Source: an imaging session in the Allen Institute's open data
# A motor cortex neuron that earned water with bursts it already had

One neuron in a mouse's motor cortex was given control of a water spout. It brought the spout to the mouth on 48 of 69 trials, yet it showed little sign of learning. It burst about as often as it had at rest, and most of its largest bursts came between trials, where they earned nothing and delayed the next chance to drink.

The cell that changed most was a bystander. It had been active three quarters of the time while the mouse waited, and it nearly stopped when the task began. At rest the two cells had taken turns, the bystander fading whenever the other came on with a dozen of its neighbours. The task took place under repeated pulses of blue light, which may have been meant to block synaptic plasticity.

## The circuit and the experiment

The cells lie 125 µm deep in primary motor cortex, in the upper part of layer 2/3. Excitatory neurons in this layer combine sensory and frontal input, excite one another and drive the deeper output neurons. In this four-month-old female mouse they carried the slow calcium indicator GCaMP6s. Twenty-three cells chosen by the experimenter, two of them nearly silent, were followed at 19 frames per second. Their signals include background from surrounding tissue. Activity is given as ΔF/F, the rise in fluorescence as a multiple of baseline, or in units of each cell's standard deviation (SD).

At the start of a trial the spout withdrew and a tone sounded. Whenever one cell, the conditioned neuron, was brighter than a threshold, the spout stepped closer. Arrival within ten seconds was a hit, and a lick then released water. The next trial could not begin until the neuron had been quiet for half a second. In published work on this task, mice improve within tens of trials, and the conditioned neuron roughly doubles its response while most neighbours change little (Daie and colleagues, 2026, preprint).

This recording comprises three minutes of rest, two short periods of light pulses alone, a ten-trial warm-up and a 17-minute main run. Two rewarded trials without traces fell between the light-only periods, and the mouse's earlier training is not documented. After every trial, blue light came on for one sixth of the previous trial cycle, typically 2.3 seconds. The microscope was blind during each pulse and unreliable for about a second afterwards.

The mouse had been injected with a virus whose contents are not recorded. The schedule resembles that used for paAIP2, a light-activated inhibitor of the plasticity enzyme CaMKII, which has been driven with one second of blue light in every five (Widmer, O'Toole and Keller, 2022). That this mouse carried such an inhibitor is only a guess.

## At rest, one cell seesaws against the group

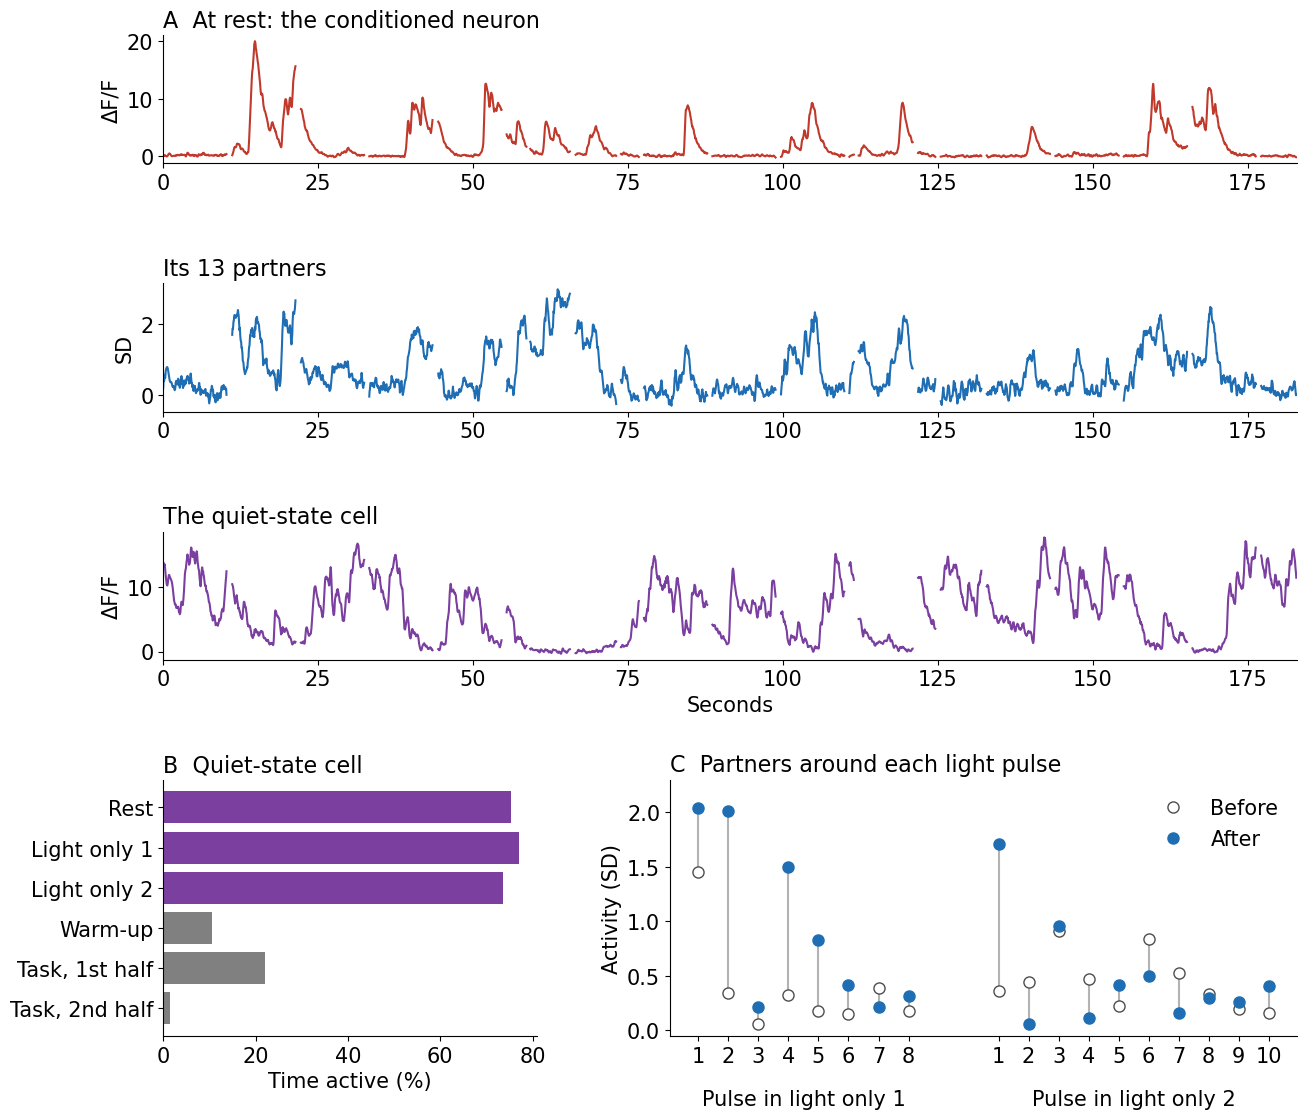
Before the task, the conditioned neuron fired in bouts separated by long silences (panel A). It produced 9.0 bursts per minute, a burst being a rise of at least 1 ΔF/F within half a second. The median peak was 6.9 ΔF/F.

It had company. Thirteen of the other 22 cells correlated with it at more than 0.25, with a mean of 0.42, each beyond what chance timing would give. These are called its partners below, and about ten still qualify after allowing for background. One cell did the opposite. This quiet-state cell stayed bright for many seconds at a time and faded whenever the group came on. Its correlation was −0.52 with the conditioned neuron and −0.60 with the partners' average, an opposition that shared background would not produce.

The likely driver is the animal's state. Small shifts of the brain, an indirect sign of body movement, correlated positively with the partners (0.41) and negatively with the quiet-state cell (−0.47). A plausible circuit is that input related to movement or arousal excites the group and, through local interneurons, inhibits the quiet-state cell. Pupil, posture and interneurons were not measured, so this remains an interpretation.

The group loosened in the task. The conditioned neuron's mean correlation with its partners fell to 0.13, and theirs with one another from 0.40 to 0.20. The pattern of which cells went together was largely kept (a correlation of 0.64 across all pairs). The loosening need not reflect learning, since the neuron's coupling had already fallen from about 0.5 to 0.14 between the two light-only periods.

## The quiet-state cell switches off when the task begins

The quiet-state cell was active, meaning more than three to four times its silent brightness, for 75% of the rest period. In the two light-only periods the figures were 77% and 72%. The warm-up began less than a minute after the second of these, and the figure dropped to 11%. It was 22% in the first half of the main run and 1% in the second (panel B). No rest followed to show whether it would recover.

The first drop is hard to blame on the optics. The cell's silent brightness was similar on either side of it, and the cell could still produce very large transients. Nor was light alone enough to cause it. The later fade is less secure, because the cell's baseline dimmed by about a quarter between the halves. Allowing for that dimming still leaves it active only 2.5% of the time.

This was not simply the seesaw held down. The partners were no more active in the main run than at rest (0.58 against 0.66 SD), and the cell's opposition to them weakened to −0.14.

The cell did not return when the mouse failed. In the first half it was active for 18% of the time in hit trials and 16% in misses. It seems to distinguish waiting from working, and to say little about how well the work is going. Sustained arousal in a thirsty animal expecting water would fit, as would a lasting change of posture.

## Light tips the seesaw only early in a series

The eight pulses of the first light-only period favoured the group (panel C). From just before a pulse to about two seconds after it, the partners rose from 0.40 to 0.94 SD, and the quiet-state cell lost 54% of its fluorescence. Each change appeared on seven of the eight pulses (p = 0.04 and 0.02), but the partners' large rises all came within the first five.

About seven minutes later, the opening pulse of the second period was again followed by a large rise, to 1.7 SD, although only a quarter of a second was recorded before it. The nine pulses after that had no consistent effect on either side, and the partners stood near 0.4 SD before and after. During the main run, pulses ranged from 0.9 to 7.7 seconds, and their length did not predict the conditioned neuron's activity afterwards (correlation −0.02).

An effect that copies the natural switch, fades with repetition and seems to return after a break looks like a mouse noticing a flash and getting used to it. Direct excitation of the cells by light should have been more repeatable. The light-only pulses were few, however, and are known only from the microscope's blind intervals. Their power may have differed between periods, and a response confined to those intervals would have been missed.

## The conditioned neuron's best bursts go unpaid

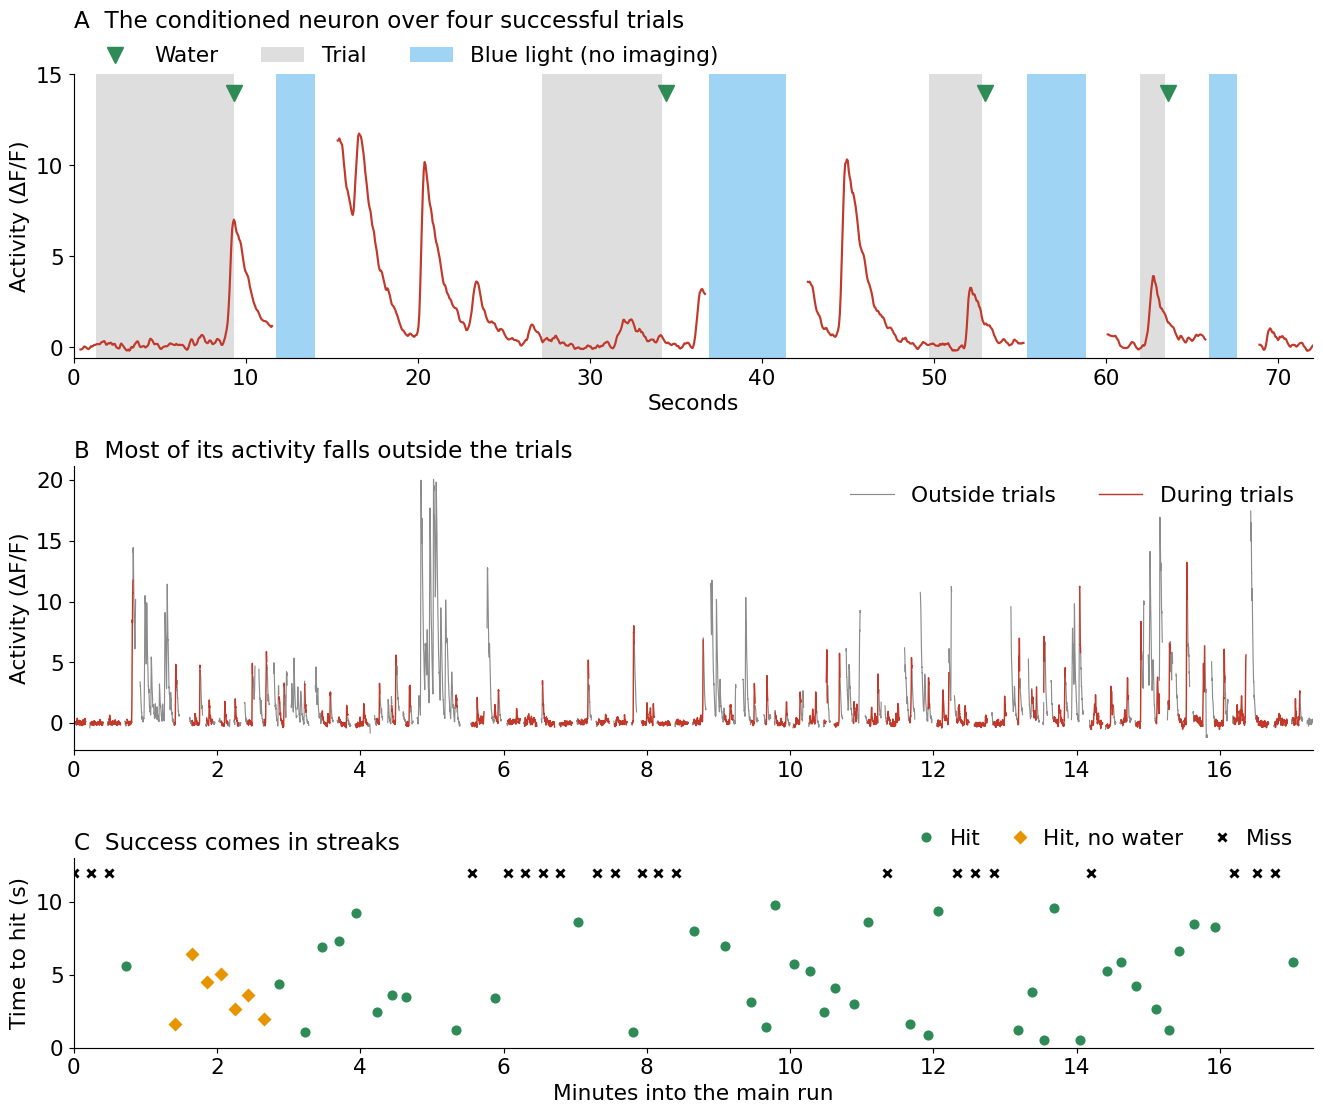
A hit usually came from a short burst after seconds of near silence (panel A). The spout took a median of 4.2 seconds to arrive, and 66% of its steps fell in the final second.

Most of the neuron's output went elsewhere (panel B). Trials took up 57% of the imaged time but held only 20% of its summed activity. The two seconds or so after the spout arrived held 23%, partly the tail of the winning burst. The remaining 57% came between trials, nearly half of it in two long bouts. Only three of the 20 largest bursts began during a trial.

This was costly. One bout reached 20 ΔF/F and held up the next trial by about half a minute. Altogether, waiting for the neuron to fall silent added 166 seconds, or 16% of the run.

The evidence that these bouts echo reward is weak. The neuron was active just after the light on 16 of 40 rewarded trials and 4 of 21 misses, and its level did not differ reliably between them (p = 0.16). A simpler account is enough. The neuron fires in clusters, and the rules start a trial only in a silence and end it at the first good burst. The rest of the cluster therefore falls outside. Applying the same rules to the activity recorded at rest gives the same imbalance: a mean of 0.2 ΔF/F inside imaginary trials and 2.9 outside, against 0.5 and 2.4 in the real task.

## Success comes in streaks and does not grow

The neuron won all ten warm-up trials. The spout was then made about half as sensitive, and the main run opened with three misses. Seventeen straight hits followed, then a slump of 3 hits in 13 trials, then 28 in 36 (panel C). A hit followed a hit 83% of the time, but followed a miss only 43% of the time (p = 0.001).

There was no upward trend. The three thirds of the run yielded 18, 14 and 16 hits out of 23, and hits came no faster. The neuron burst 9.9 times per minute, close to its 9.0 at rest, but its bursts were about half as large, with a median peak of 3.6 ΔF/F. Its mean activity was 1.28 ΔF/F in the first half and 1.33 in the second, below the 1.9 of rest. Its resting activity, played through a model of the spout, would have won about 50% to 77% of trials, depending on how the trials are placed. The real score of 70% lies within that range.

Some observations favour a degree of control. Starting from silence, the neuron burst 9.1 times per minute in trials against 4.5 at rest, although the resting figure comes from only eight events (p = 0.07). It had also been less active in the light-only periods, at 3 to 5 bursts per minute, enough to win 20% to 70% of model trials. And its activity in the winning second grew from 1.4 to 3.3 ΔF/F between the first and last thirds.

That growth probably has a duller explanation. The neuron's baseline fluorescence fell by 46% over the run, and the typical cell's by 36%, presumably through drift of the image or bleaching. The threshold barely moved until the last trial. The rise needed to move the spout thus climbed from about 0.3 to 1.2 ΔF/F, and only larger bursts could win. In absolute fluorescence the growth was not reliable (p = 0.3). In the model, restoring the original baseline gains about five hits among the 21 misses, so the dimming could have hidden a modest improvement.

Dimming does not explain the whole slump. Measured against the neuron's own baseline, bursts from silence fell from 15 per minute in the winning streak to 4.5 in the slump. Some slow change in the drive to this cell, lasting minutes, probably set the streaks. Flat performance is what a plasticity blocker might produce. It is also what one might expect of a neuron that was good enough from the outset, and without a control session the two cannot be separated.

## The partners answer the start of a trial and join the bursts

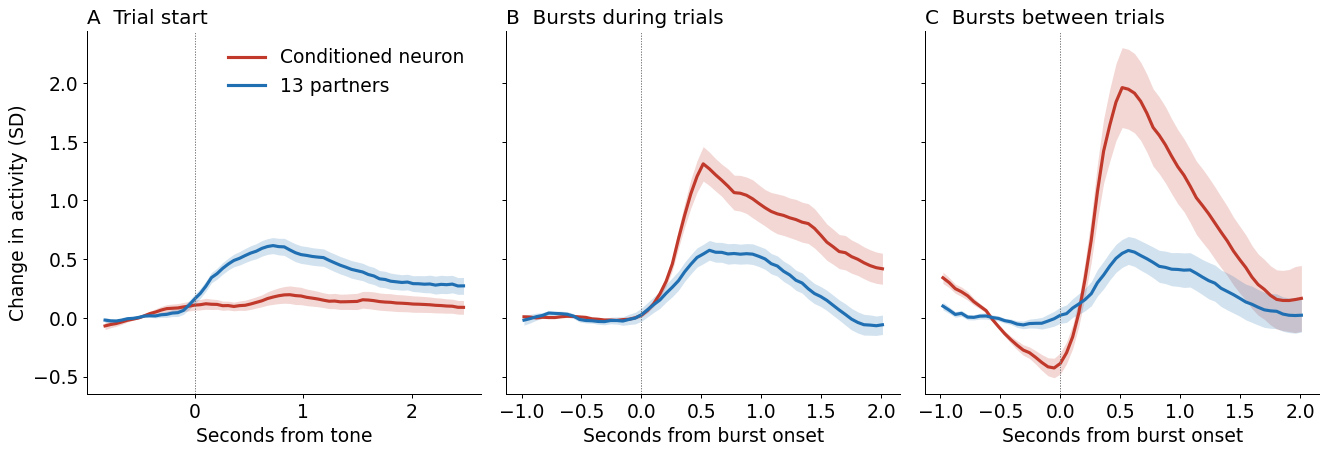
The start of a trial stirred about half of the cells (panel A; shading shows standard errors). Nineteen of the 23 brightened in the first second, but only 12 did so beyond the background. The quiet-state cell dimmed. The partners rose by 0.49 SD on average, answering either the tone or the spout's withdrawal a fifth of a second earlier. This response did not adapt over the 17 minutes and was intact during the slump (0.52 SD), so the circuit was still registering each trial while the mouse failed.

The conditioned neuron took little part. It rose by 0.15 SD on average, with a median of only 0.07 ΔF/F, and it burst no more often in the first second (5.9 per minute) than later in the trial (9 to 10). Experimenters in this task deliberately choose cells with weak responses to trial start (Daie and colleagues), so this is probably selection. The circuit's most dependable response was thus of little use. The neighbours' activity in the first second did not predict a hit: it scored 0.48 on a scale where 0.5 is chance and 1 is perfect.

When the conditioned neuron burst, however, the partners rose with it, by about 0.5 SD (0.3 beyond the background), more than in any of 1,000 time-shifted comparisons. Neither side led by more than about 0.15 seconds. The partners rose about as much between trials as during them (panels B and C), so they were not simply responding to the approaching spout.

Gross movement is not a full explanation either. The brain was displaced by more than a micrometre in 41% of measurements during bursts within trials, when the mouse was often starting to lick. During bursts between trials the figure was 16%, not far above the 10% away from bursts. Only 8 of 52 such bursts came with a detected lick.

Because the group moves together, few cells are needed to recognise the winning second, with its burst and approaching spout. On held-out trials, the 22 neighbours distinguished it from other seconds with a score of 0.85, where shuffled data rarely exceeded 0.62. The best single neighbour scored 0.84 and ten random ones 0.81. One random neighbour scored 0.67, no better than the background alone. The conditioned neuron itself scored 0.95.

The likeliest picture is a shared input that reaches the whole group, with the conditioned neuron needing something more than the start of a trial supplies. That could be a second input or a higher threshold for bursting. The recording cannot distinguish shared input from connections among the cells themselves.

## The group subsides after a hit, with or without water

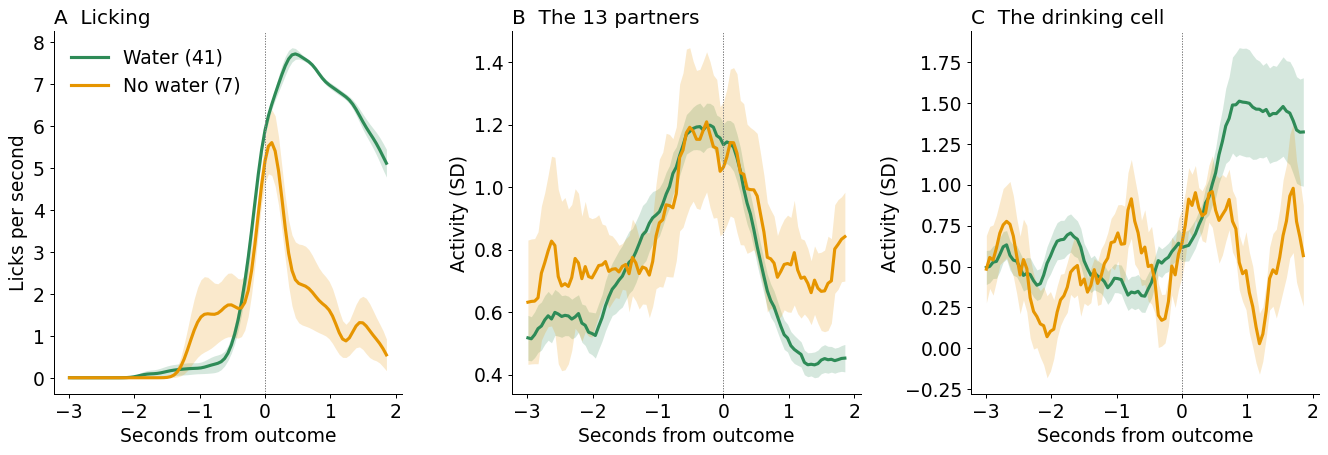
The partners peaked just before water arrived and then fell, from 1.16 to 0.45 SD within two seconds (panel B). They fell on 40 of 41 rewarded trials and ended slightly below their mid-trial level, while the mouse was licking about seven times a second. The group therefore does not follow licking as such. It accompanies whatever comes before it.

Only one cell of the 23 rose reliably during drinking (panel C). It did so on 33 of 41 trials, usually modestly, with a median of 0.11 ΔF/F and occasional large transients. It was not one of the partners. If the mouse was already trained, such scarcity would fit a report that motor cortex pyramidal neurons respond strongly to reward only while it is new (Lee and colleagues, 2022).

An accident provided a test. On seven consecutive hits early in the run, the lick was credited to a second sensor and the rig delivered no water. Licking fell away within about half a second (panel A), to a median of 5 licks in two seconds instead of 13. Twice, a long lick bout began seconds later, so water may have been given by hand.

No cell signalled the omission reliably. The partners fell on all seven trials, though less far, to 0.73 SD, which differs from all rewarded trials (p = 0.03) but not from the ten closest in time (p = 0.16). The drinking cell failed to rise, although seven trials are too few to establish a difference. Much of the partners' decline thus occurs without water, and may simply mark the end of the burst.

The conditioned neuron carried on. It won the trial after every one of the dry hits, in a median of 4.4 seconds, and its slump began only after nine more rewarded trials. A minute and a half of missed payments did not stop its bursts, but that is too short to show whether reward sustains them.

## What this session adds

In this one mouse, a neuron ran a brain–computer interface at 70% success with little evidence of learning. Its bursts belonged to a group that was already active together at rest, and the clearest change when the task began was the silencing of one cell that controlled nothing, perhaps reflecting arousal. To learn whether the blue light prevented a more specific change would take the same mouse, on the same task, with the light off.

